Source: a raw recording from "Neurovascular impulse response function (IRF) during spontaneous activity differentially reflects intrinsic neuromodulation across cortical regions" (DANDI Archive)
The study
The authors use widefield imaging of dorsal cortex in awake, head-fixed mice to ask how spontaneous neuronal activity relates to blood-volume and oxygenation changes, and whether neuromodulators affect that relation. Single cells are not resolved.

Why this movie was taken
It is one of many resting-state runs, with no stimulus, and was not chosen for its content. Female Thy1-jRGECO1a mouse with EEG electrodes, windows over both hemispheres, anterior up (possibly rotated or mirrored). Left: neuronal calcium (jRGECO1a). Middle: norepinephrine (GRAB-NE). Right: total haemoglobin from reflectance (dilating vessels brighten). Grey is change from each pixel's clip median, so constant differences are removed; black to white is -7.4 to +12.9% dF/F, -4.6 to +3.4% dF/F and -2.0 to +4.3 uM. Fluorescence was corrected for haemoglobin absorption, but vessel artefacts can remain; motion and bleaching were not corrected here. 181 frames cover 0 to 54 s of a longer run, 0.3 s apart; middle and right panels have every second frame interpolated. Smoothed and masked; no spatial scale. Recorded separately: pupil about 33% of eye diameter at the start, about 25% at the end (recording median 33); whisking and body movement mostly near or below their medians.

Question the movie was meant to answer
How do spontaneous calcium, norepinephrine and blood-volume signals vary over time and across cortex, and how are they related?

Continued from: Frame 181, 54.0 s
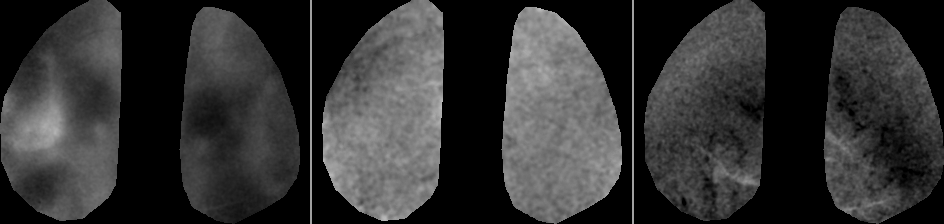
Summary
In this resting cortex, pyramidal networks alternate within fractions of a second between synchronized firing and silence, and arterioles follow some of this activity more slowly. Calcium moves between roughly mirrored lateral, frontal, central and posterior territories, consistent with callosal or shared thalamic drive. Lateral cortex fires to the top of the range at 9.0-9.9 s, and blood volume peaks at 10.8 s. A medial-central surge at 21.0 s is followed by branching dilation that outlasts it until about 24 s. Repeated central firing precedes strong dilation at 36-37 s, which reverses below median by 39.3 s. A burst sequence from 46.5 s fills central and posterior vessels through 48.6 s. Three broad volleys at 49.8, 50.4 and 51.3 s then precede the largest blood-volume rise, peaking near 52.2 s. By 54.0 s central vessels are below median. The norepinephrine signal varies diffusely, opposite to blood volume. It has no steady trend until about 45 s, then averages about 1.4% dF/F lower while blood volume rises. The pupil shrinks gradually through the run, suggesting falling arousal. Head-fixed mice often drift into sleep, when blood volume rises strongly (PMC7758068), so drowsiness may favour the late dilations, although the EEG is not shown.

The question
The movie answers the question partly. Calcium is fast, regional and often bilateral; blood volume is slower and strongest along arteriolar branches in central and posterior cortex. Regional calcium and blood volume are uncorrelated at the same moment but correlate at about 0.25-0.55 when blood volume lags by 0.9-1.8 s. Coupling is selective: the lateral surge at 52.5 s has no response by 54.0 s. Norepinephrine mirrors blood volume (global r about -0.8), as constriction would predict. Two other runs of this mouse agree (about -0.7), but two other mice with the working sensor (about -0.2) and a control with a norepinephrine-insensitive sensor (about -0.2) do not. The control argues against simple haemoglobin artefact as the whole explanation; the other mice argue against a general noradrenergic rule. Vessels also invert in the norepinephrine channel at strong dilation (36.6, 48.0 s), and under two-photon imaging much of the GRAB response can be haemodynamic (PMC12119086). Its vascular role remains unresolved, and causality is untested.

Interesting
First, central firing recruits dilation more than equally bright lateral or frontal firing. About a second after strong local firing, blood volume rises on average by 0.7 uM in central cortex, 0.5 in posterior, 0.4 in lateral and 0.2 in frontal; before 45 s, posterior cortex is no better than lateral. Lateral firing can still dilate vessels (9-11, 12-13 s). Arteriolar supply, burst duration or conducted dilation could differ by region. I am moderately sure of the pattern, less of the cause. Region-by-region response functions over full runs, then matched optogenetic stimulation with two-photon arteriole imaging, would test it.

Second, compact frontal foci recur in the same mirrored positions (7.8-8.7, 11.4, 18.0, 29.4, 33.0, 34.2, 41.7, 45.9-46.5, 50.1-50.7 s), rising and falling together (r about 0.9), with little local dilation. This suggests a stable callosal or thalamocortical motor circuit. I am confident they recur, but unsure of their identity. Motor mapping, alignment to whisking and EEG, and silencing one side would test this.

Third, central vessels fall below median after strong dilation (39.3-41.7, 54.0 s). Norepinephrine is near its highest at 39.6 s but not at 54.0 s, so vascular undershoot, reduced firing or delayed constriction are all possible. My confidence is moderate to low, as two episodes are few. Adrenergic blockade, arteriole diameter imaging and a ligand-insensitive GRAB control in the same mouse line would separate these.

